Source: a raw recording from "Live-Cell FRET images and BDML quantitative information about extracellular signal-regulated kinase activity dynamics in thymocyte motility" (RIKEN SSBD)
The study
Two-photon time-lapse imaging of mouse T-lineage cells carrying a nuclear FRET biosensor for ERK activity (Lck-EKAREV-NLS), in a lymph node, an explanted thymic lobe and thymic slices. In overlay experiments, sorted thymocytes, with or without pretreatment with the MEK inhibitor U0126, were seeded onto unlabelled C57BL/6 thymic slices.

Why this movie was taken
It is one of several no-inhibitor control recordings of CD4/CD8 double-positive thymocytes in the cortex, collected for comparison with U0126-pretreated cells filmed on other dates. Green is CFP + FRET channels, magenta is red-channel autofluorescence, blue is probably collagen second harmonic (channel identities inferred). Labelled thymocytes are few, possibly dim, smooth green discs about 5-7 µm across. Most signal is inferred to be host autofluorescence: white or magenta bodies (dendritic cells according to the paper) and small green specks or clusters. Colour and brightness do not report ERK activity. Single panel, 127 µm wide, 0.199 µm per pixel; maximum projection of 11 planes 3 µm apart, so cells can enter or leave in depth. 60 frames, about 34.8 s apart, 0 to 34.2 min. Contrast is fixed and the brightest bodies are clipped; tissue and focus drift are uncorrected.

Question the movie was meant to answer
Whether and how do untreated double-positive thymocytes move within the cortex of a thymic slice?

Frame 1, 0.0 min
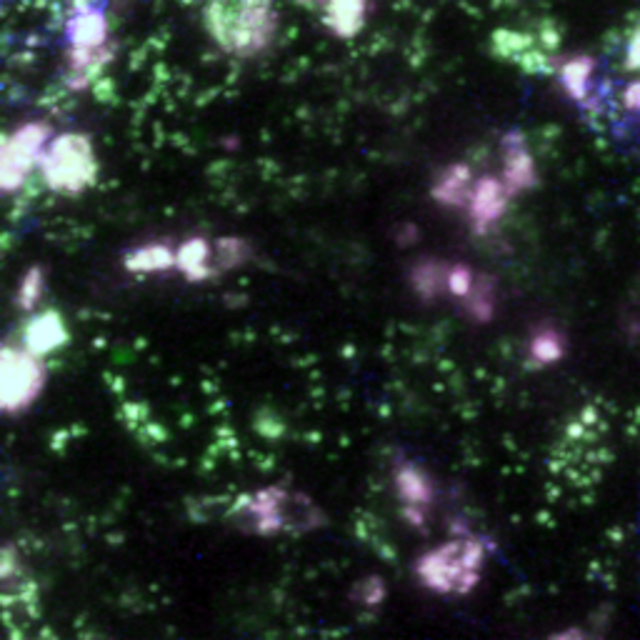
The thymic cortex is a dense meshwork of epithelial cells packed with CD4/CD8 double-positive thymocytes, which crawl through it by actomyosin-driven shape change. In other work, thymocytes move at about 6-8 µm/min before positive selection [PMC4528182], which lets each cell sample self-peptide-MHC on many stromal cells; strong TCR engagement can arrest them [PMC3660248] and activate ERK. Here only the seeded thymocytes carry the nuclear ERK biosensor, so the unlabelled host thymocytes that probably fill much of the dark space go unseen. With MEK uninhibited, this recording gives the baseline motility against which U0126-treated cells can be compared.

At the start, the host tissue supplies nearly all the signal. Large autofluorescent bodies, attributed to dendritic cells, lie scattered among granular clusters that are probably lysosomal or lipofuscin-like material in macrophages or stromal cells. Sparse fibrous signal near the upper corners is probably collagen of capsule, septa or vessels. The best thymocyte candidate is a smooth disc about 5 µm across, roughly 10 µm from the edge of a bright angular host body; unlike the granules it has almost no red autofluorescence. A fainter disc of the same kind lies among the granules to the right of the paired upper-left host bodies. Because the reporter is nuclear, each disc marks the nucleus, and any leading edge or uropod is invisible. One frame cannot show whether these cells are migrating or arrested.

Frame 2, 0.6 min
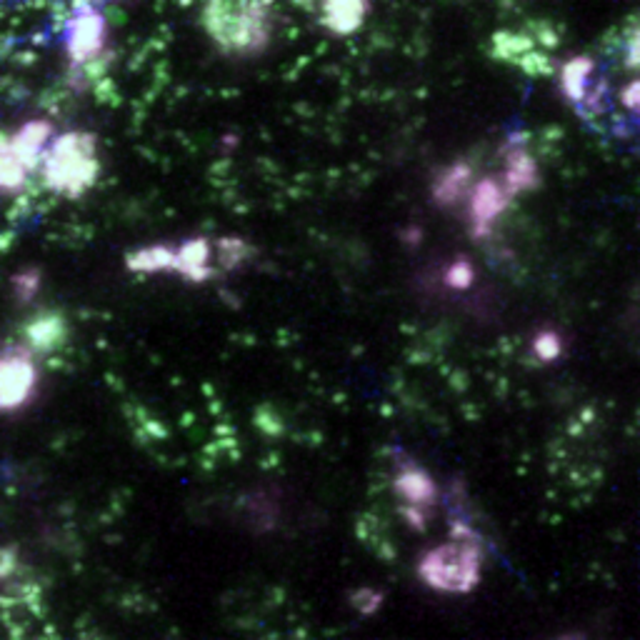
The double-positive thymocytes behave differently from one another over this interval, though one step cannot give a reliable speed. The faint reporter-only nucleus among the granules right of the paired upper-left host bodies stays within about 1 µm of its starting place. The candidate beside the angular host body has instead nearly vanished, leaving a faint trace in place. A dim reporter-only disc now sits about 20 µm from it among the lower granules, and another is clear beside the large host body near the upper-left collagen.

Linking the vanished disc to the one among the lower granules would require over 30 µm/min, well above what is usual for cortical thymocytes. The latter is more likely another cell, perhaps the faint smear seen about 6 µm away at the start. If so, it moved at roughly 10 µm/min, which is fast but plausible for an amoeboid cell.

Several host bodies, including a dendritic-like cell in the lower tissue, dimmed without moving sideways. The slice has therefore probably shifted in depth, which could also hide or reveal thymocytes without any crawling.

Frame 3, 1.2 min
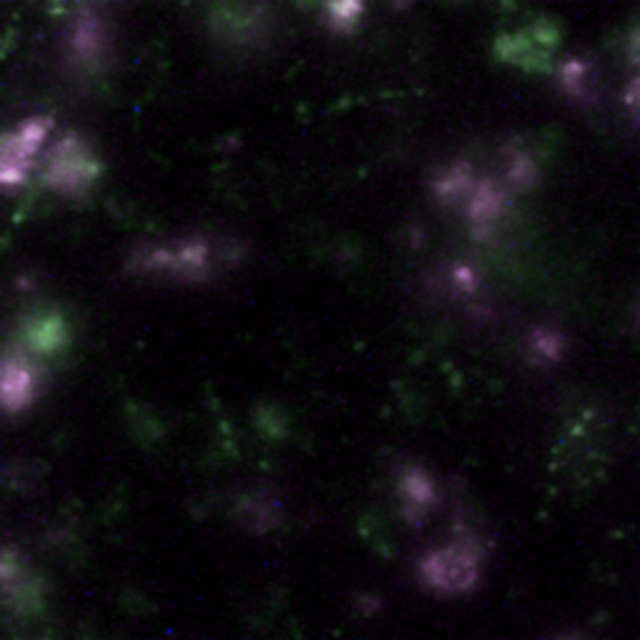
The thymocytes' behaviour cannot be read over this interval, because the imaged volume has apparently shifted relative to the cortex. Host bodies keep their lateral positions but dim and soften together: the elongated body between the left-hand clusters and the centre fades to a haze, and most granules of the surrounding stroma or macrophages disappear. Dozens of cells would not lose their autofluorescence together in 35 s, and bleaching would not erase the collagen signal near the upper corners, which is also lost. A change of depth, perhaps with poorer light collection, fits better and strengthens the earlier suspicion.

All the reporter-only discs, including the stationary one right of the paired upper-left host bodies, are no longer discernible. These thymocytes may have crawled away or may still be in place outside the sampled planes. The suggested 10 µm/min therefore remains an unconfirmed one-step link, and the loss of the discs says nothing about death, arrest or ERK activity.

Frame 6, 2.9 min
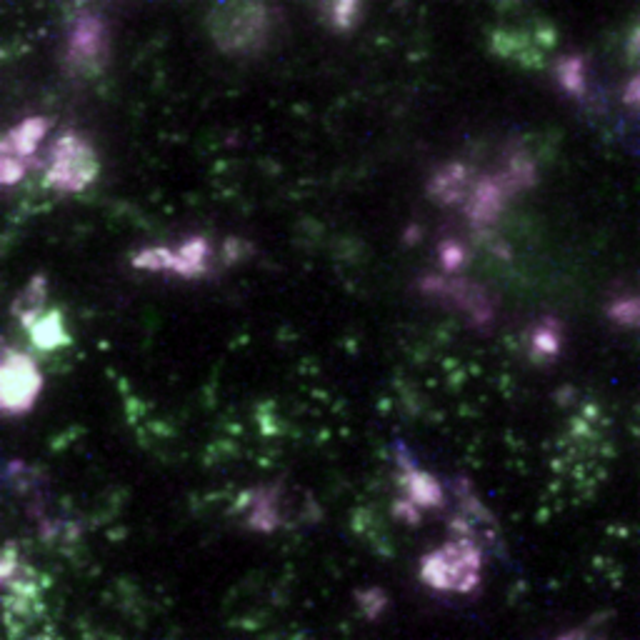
The cortical stroma has stayed largely in place while its structures return to focus, which strengthens the case that depth drift, rather than bleaching or cell death, caused the earlier fading. Host bodies and lysosome-like granules brighten together, mostly between 2.3 and 2.9 min, and collagen reappears faintly near the upper-right bodies. Sharper outlines of the dendritic-like cells therefore do not show activation or spreading.

One thymocyte has evidently stayed put through the blackout: the faint reporter-only nucleus right of the paired upper-left host bodies returns within about 1 µm of its place at 0.6 min. Another dim, smooth, reporter-only disc about 4-5 µm across now lies in the dark space roughly 12 µm below the elongated host body. It could be the first candidate, about 10 µm from where it was, or another cell brought into the sampled planes; with no clear track, no speed can be assigned to it.

A small red-autofluorescent body right of centre is displaced about 5 µm while its neighbour barely shifts. It may be a moving host phagocyte, or a different part of the stroma coming into focus; lacking a clear reporter signal, it cannot stand in for thymocyte motility.

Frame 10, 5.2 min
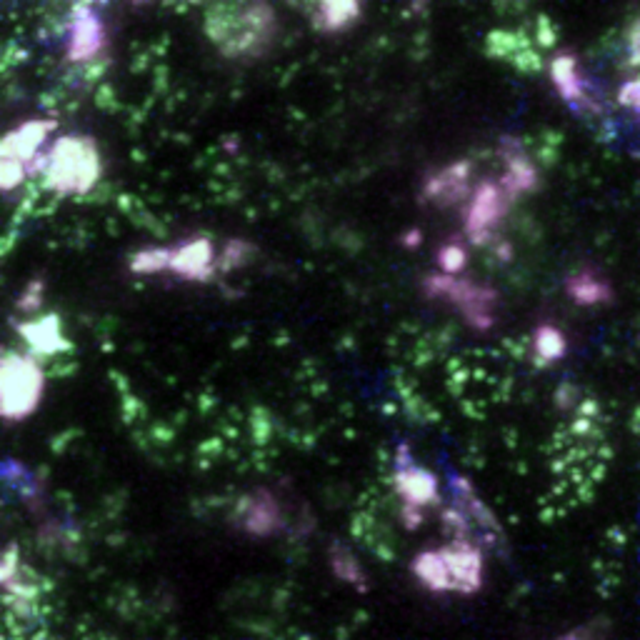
At least one double-positive thymocyte is probably crawling through the cortex. The smooth reporter-only nucleus below the elongated host body is still there at 3.5 min, slightly closer to the angular body. Only faint traces lie along the same path at 4.1 and 4.6 min, the second nearest the angular body, and by 5.2 min a clear disc sits slightly back from that point, about 8 µm from its 2.9 min place. If this is one cell, its net rate is about 4 µm/min and its actual path somewhat longer, a modest speed for a cortical thymocyte. Approach to the host body does not show contact or TCR signalling. By contrast, the nucleus right of the paired upper-left host bodies brightens and moves only about 2-3 µm.

Two red-autofluorescent host cells, probably dendritic cells or macrophages, clearly migrate. The right-hand one travels about 9 µm past a nearly fixed neighbour, elongating midway; the lower one barely moves until 3.5 min, then covers a similar distance and stretches. Neighbouring stroma stays put while its granules and collagen sharpen, so focus recovery cannot explain these paths, and the slice evidently still supports cell motility.

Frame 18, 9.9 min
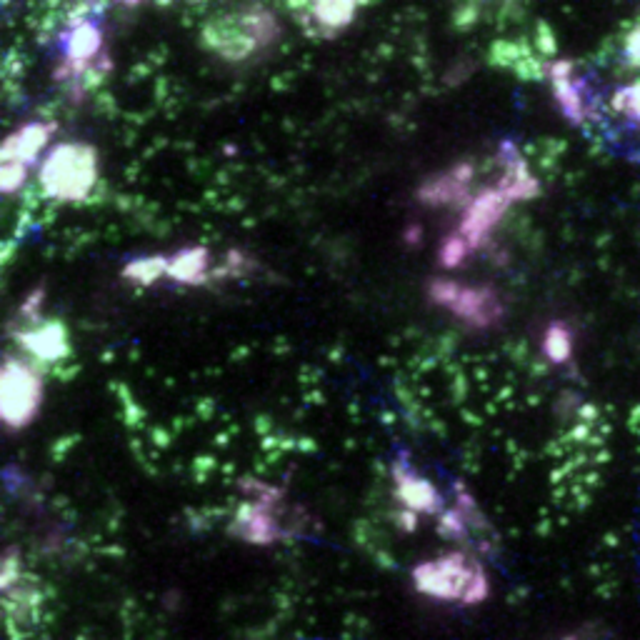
Double-positive thymocytes both crawl and stay put in a cortex whose stroma is now steady. The nucleus near the angular host body can be followed in every frame from 5.2 to 8.1 min. It winds through about 10 µm in 1-4 µm steps, roughly 3-4 µm/min, yet ends only about 4 µm from where it began, so it turns often rather than heading anywhere; it then fades to a trace. The nucleus right of the paired upper-left host bodies shifts about 3 µm by 6.4 min, then largely holds its place. Another smooth, reporter-only disc appears near the lower-centre host cell at 8.1 min and ends only about 2 µm away by 9.3 min. A greener patch about 7 µm off at 5.8 min may be the same cell, but it overlaps host autofluorescence.

The host phagocytes move farther. The right-hand one advances about 11 µm, fading until it has probably left the sampled planes. The lower one covers about 13 µm toward the lower-centre cell by 8.1 min and then overlaps it in projection; contact is unproven. Thin processes become evident on this pair by 9.3 min, as expected of dendritic-like cells. Nearby, lysosome-like granules rearrange from an upright cluster into a row while neighbouring granules stay put, suggesting local transport or movement of a stromal process.

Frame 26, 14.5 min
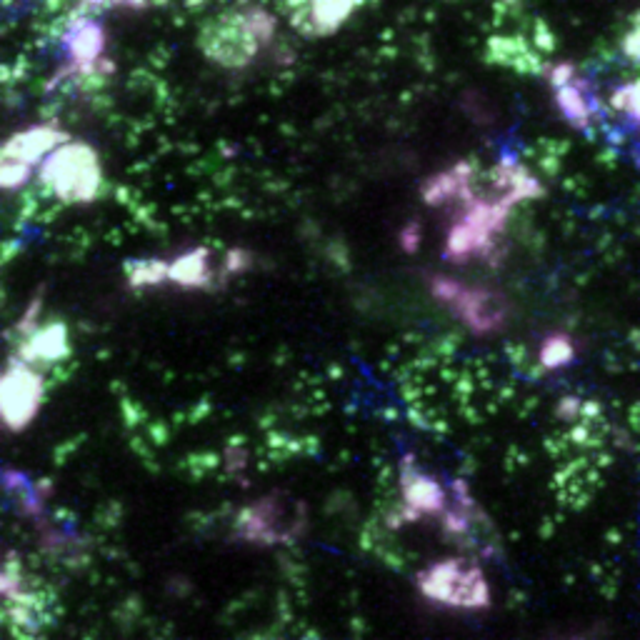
Double-positive thymocytes again show both movement and near-arrest. A reporter-only nucleus beside the large collagen-associated host body near the upper-left edge travels about 10 µm from 11.6 to 13.3 min, close to 6 µm/min, first toward that body and then along it, before fading there. A second appears on the other side of the same body at 12.8 min and shifts only about 1 µm by 14.5 min. The nucleus right of the paired upper-left host bodies also keeps its place, wavering by 1-3 µm; if this is a pause, its cause is not visible. A smooth patch a few µm from the lower-centre host cell brightens nearly in place, but it carries as much red autofluorescence as the stroma and is unlikely to be a thymocyte.

The host phagocytes are mainly reshaping. The large dendritic-like cell on the right draws in its oblique arm over the first few minutes and becomes more compact, probably by actomyosin contraction. The lower-centre cell dims and ends as a partial rim around a dark, nucleus-sized space, which could be its own nucleus or an unlabelled thymocyte. A red-autofluorescent fragment appears among nearby granules by 11.6 min and lies about 6 µm away by 14.5 min; it may be a process or a separate cell.

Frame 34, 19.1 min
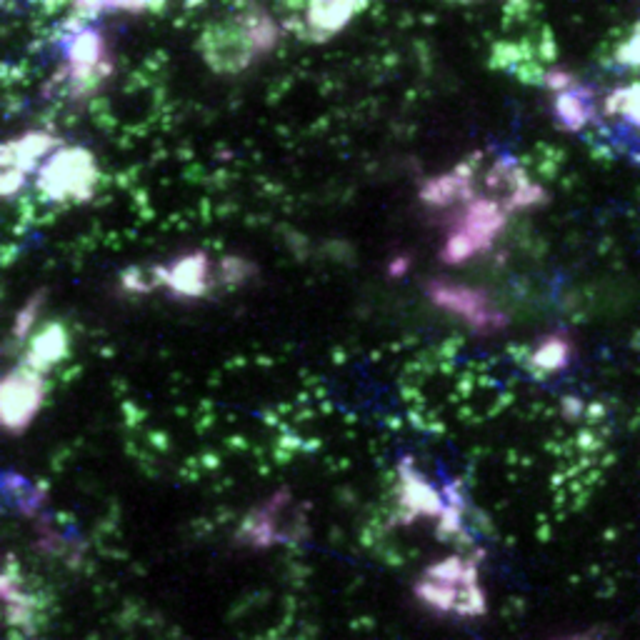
The double-positive thymocytes move little here. The nucleus right of the paired upper-left host bodies is now distinct, smooth and reporter-only; it wavers by 1-3 µm from frame to frame and ends about 4 µm from its 14.5 min place, still beside the same small red-autofluorescent spot. Such confinement could be a TCR-driven pause, a cell wedged in the stroma or an unhealthy cell; nothing here separates these. Another reporter-only nucleus comes into view near the upper-left collagen at 16.8 min, is clearest at 17.4 min and moves about 3-4 µm by 18.6 min before becoming unclear. The patch near the lower-centre host cell keeps its red component and its place, as expected of stroma.

Host cells keep remodelling. The elongated body thins at its waist into a narrow strand, while the ring-like red-autofluorescent cell on the right flattens into a spindle; both probably reflect cytoskeletal reshaping. A small red-autofluorescent fragment nearby creeps, then jumps about 3 µm between 18.5 and 19.1 min, perhaps as a moving process tip. Most surrounding stroma stays in place, so slice-wide drift cannot explain these local changes.

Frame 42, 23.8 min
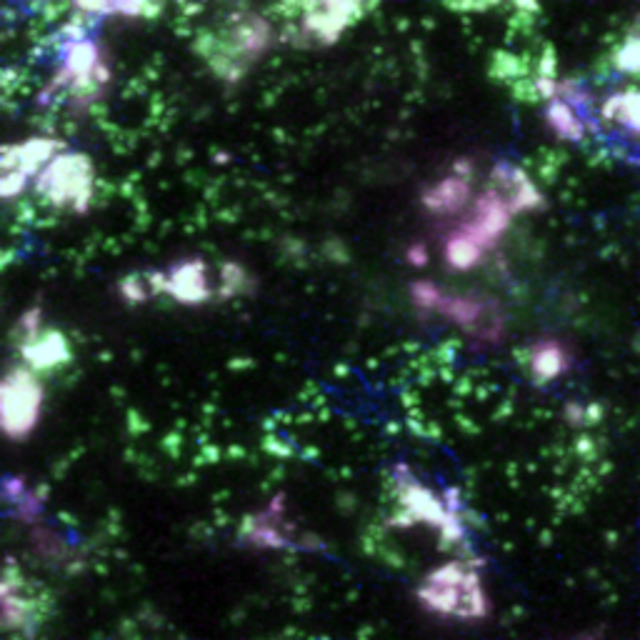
One double-positive thymocyte remains confined while another may be moving. The reporter-only nucleus right of the paired upper-left host bodies dims at 20.9 and again at 23.8 min but recovers in between and stays within a few µm, so its dimming probably reflects depth rather than departure. A single reporter-only disc at 19.7 min lies about 9 µm from the one last seen near the upper-left collagen at 18.6 min; one cell would have moved at about 8 µm/min, but the link is uncertain. From 22.6 min a faint reporter-like signal appears beneath the waist of the elongated body and fills the groove there by 23.8 min, perhaps a thymocyte squeezing past. The smooth patches beyond that body carry red autofluorescence like the stroma, so they are not thymocyte nuclei.

Host cells are more active. The small red-autofluorescent fragment advances steadily about 4-5 µm toward the large right-hand dendritic-like cell, changing shape against the tissue shift, so it is moving itself, as a small cell or process tip. That dendritic-like cell gathers its lower end into a bright knob, and the spindle below gains a rounded end, probably by cytoskeletal reshaping. Near the central collagen, a row of lysosome-like granules closes into one short rod, suggesting clustering by transport or shortening of a stromal process; fusion is unproven.

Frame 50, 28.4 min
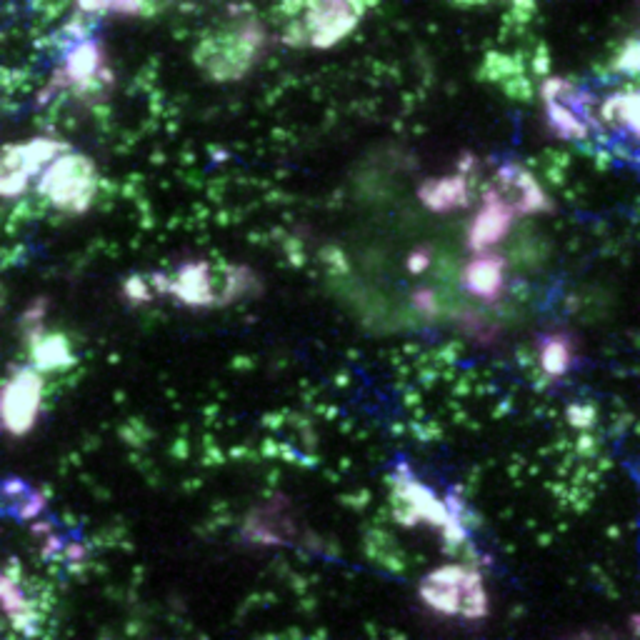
Two double-positive thymocytes can be recognised. The reporter-only nucleus right of the paired upper-left host bodies stays within about 4 µm, as it has since early in the recording. The signal beneath the waist of the elongated body becomes a clear reporter-only disc at 24.3 min, is lost from 24.9 to 26.1 min, and returns fainter, separating from the body by 27.8-28.4 min. If it is one cell, it has moved about 4 µm away, slowly, after pressing into the groove. The two patches beyond the elongated body now resolve into irregular granules, as expected of stroma.

The dendritic-like cell changes most: its bright knob stays beside the arm until 26.7 min, then moves about 5 µm away by 27.8 min, leaving a dim gap. It may be a rapidly extending process with a thin neck, or a separate small phagocyte; fission is unproven. Below it, the spindle's middle fades.

Around them, a diffuse region roughly 40 µm across emerges, mostly after 26.7 min, far too large for a thymocyte nucleus. Its red component is proportionally similar to that of the stromal granules, so it is probably host autofluorescence rather than released reporter. It could be a large host structure approaching the sampled planes, or a bleb or fluid-filled space in damaged tissue; it does not report ERK activity.

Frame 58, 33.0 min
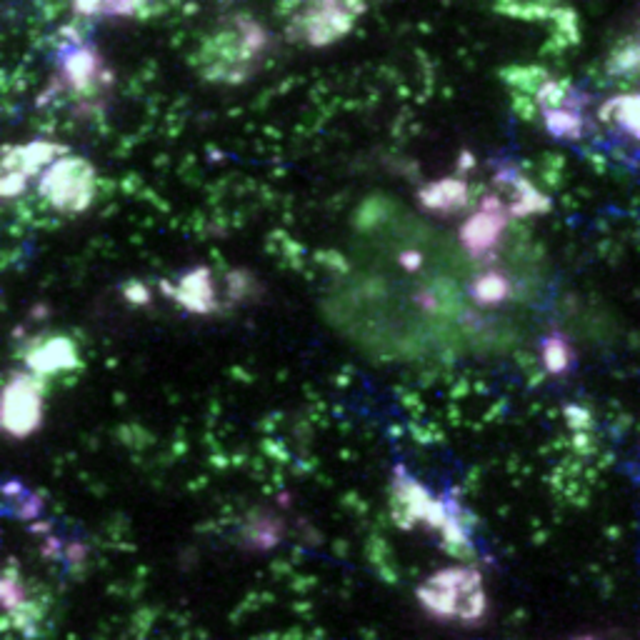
Double-positive thymocytes crawl clearly here. One smooth, reporter-only nucleus enters a dark space ringed by granules, above and left of the diffuse region. Followed in every frame from 30.7 to 33.0 min, it travels about 9-10 µm, roughly 4 µm/min, crossing the space toward the granules on the far side. A second slips between the upper-right granule clusters, stretched at 30.2 min, and covers about 13 µm by 32.5 min, between 5 and 6 µm/min. Tissue shift is far too small to carry either. The cell beneath the elongated body moves a few µm farther off by 30.2 min and is then lost, while the one right of the paired upper-left host bodies still keeps its place. In the same slice, then, some thymocytes wander while another remains confined.

The diffuse region brightens, and its smooth lower border advances about 4-5 µm over the granular stroma. The dense, rounded patch at its upper edge has the same red component as the region and is probably part of it, not a nucleus. Nearby host bodies stay sharp, but a large structure rising at one edge of the imaged depth would leave them so; a bleb or fluid-filled sac remains possible.

The dendritic-like cell's arm becomes rounder, while its former knob remains apart and only wobbles. The elongated left-hand body loses its thin connection, probably by retraction or thinning below detection. The upper-right granule cluster spreads sideways, mainly after 31.3 min, suggesting a reshaping stromal cell.

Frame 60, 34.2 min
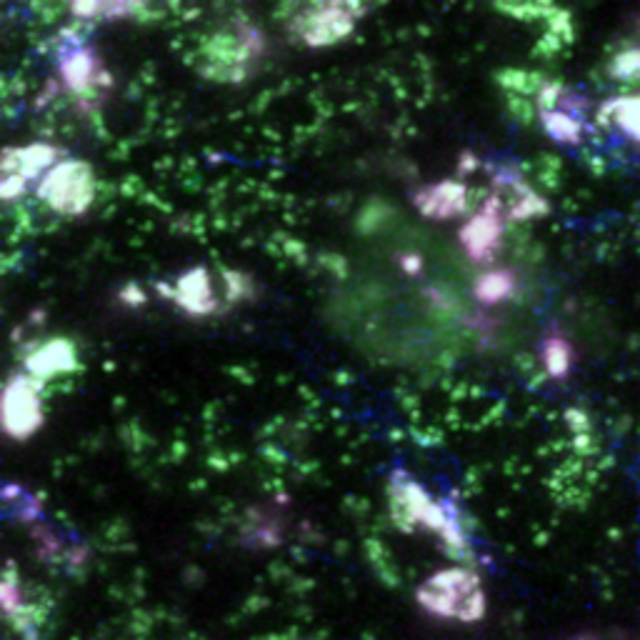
The double-positive thymocyte that crossed the granule-ringed space keeps moving: by 33.6 min a fainter disc lies about 4 µm farther on, at the granules of the far side, and it is gone at 34.2 min, having probably left the sampled planes. The nucleus right of the paired upper-left host bodies is still present, dim and in place. The dense patch at the edge of the diffuse region dims together with that region and shifts only about 1 µm, as expected if it belongs to it.

The diffuse region's lower border softens without a clear further advance. Meanwhile the dendritic-like cells above show finer internal texture, and the right part of the elongated host body sharpens from a haze into an angular fragment. A small depth change probably contributes, so these are weak evidence for new cell reshaping. The former knob stays separate.

Over the recording, untreated thymocytes show two behaviours: short, turning walks at about 4-6 µm/min that last only a few minutes before the cells leave view, and one cell confined to a few µm for almost the whole half hour. Host phagocytes migrate and reshape alongside them. With so few and such short tracks, this is a glimpse of baseline motility rather than a measurement of it.

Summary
In the thymic cortex, double-positive thymocytes crawl among stromal cells by actomyosin-driven shape change, sampling self-peptide-MHC. Here only seeded cells carry the nuclear reporter, so host autofluorescence dominates; thymocyte nuclei stand out as smooth discs with almost no red component. From 0.6 to 2.9 min, host bodies and collagen fade and return together, probably through focus drift. One nucleus, among granules right of the paired upper-left host bodies, is present from the start to 34.2 min apart from that blackout and brief dimming; it moves about 5 µm in the first 6 min, then mostly stays within 4 µm of one place. Others cross the view for a few minutes: one near the angular host body (2.9-8.1 min), one beside the upper-left collagen (11.6-13.3 min), one beneath the elongated body (22.6-30.2 min), and two in the upper tissue (30.2-33.6 min). Meanwhile two host phagocytes migrate about 9-13 µm in successive bouts before 9.9 min; later the elongated body thins and divides, a dendritic-like cell's knob comes to lie apart from its arm by 27.8 min, and a diffuse region expands, mostly after 26.7 min. The tissue also creeps about 5 µm overall, so small slow displacements are not evidence of crawling.

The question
Untreated double-positive thymocytes do move within the cortex, but not all of them. The best walks are the late ones: about 13 µm in 2.9 min (30.7-33.6 min) and about 13 µm in 2.3 min (30.2-32.5 min), close to 5-6 µm/min. Near the angular host body, a cell winds through about 10 µm from 5.2 to 8.1 min with a net shift of only 4 µm. These rates are slightly below the 6-8 µm/min reported before positive selection [PMC4528182]; sampling every 35 s and projecting depth both underestimate path length. In contrast, one cell is confined for about half an hour. It could be paused by TCR engagement, trapped or unhealthy. Tracks are too few and short for reliable statistics on speed, turning or arrest, and nothing here reports ERK activity.

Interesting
1. One thymocyte stays beside the same small red-autofluorescent spot and collagen fibre while others crawl past elsewhere. Strong self-ligands arrest thymocytes in other slices [PMC3660248], but a trapped or dying cell would look similar. The confinement is fairly certain, its cause is not. A calcium or ERK ratio readout, a viability dye and MHC blockade would test this.

2. The diffuse region reaches about 40 µm late on, after fainter haze earlier. Its red component matches host autofluorescence, not the reporter, and in another control recording similar haze sharpened in place into large autofluorescent bodies. A host structure drifting into the imaged depth is therefore likely; a bleb or fluid-filled sac remains possible. Full z-stacks, a membrane label and a viability dye would distinguish these.

3. The elongated host body thins and divides beside dark, rounded spaces a few µm wide (23.8-34.2 min), and a labelled thymocyte fills the groove beneath its waist at 23.8-24.3 min before moving off. Thymocytes may press between its processes, or the spaces may be vacuoles or its own nucleus. My confidence is low. Labelling host thymocytes, nuclei and stromal membranes would show which.

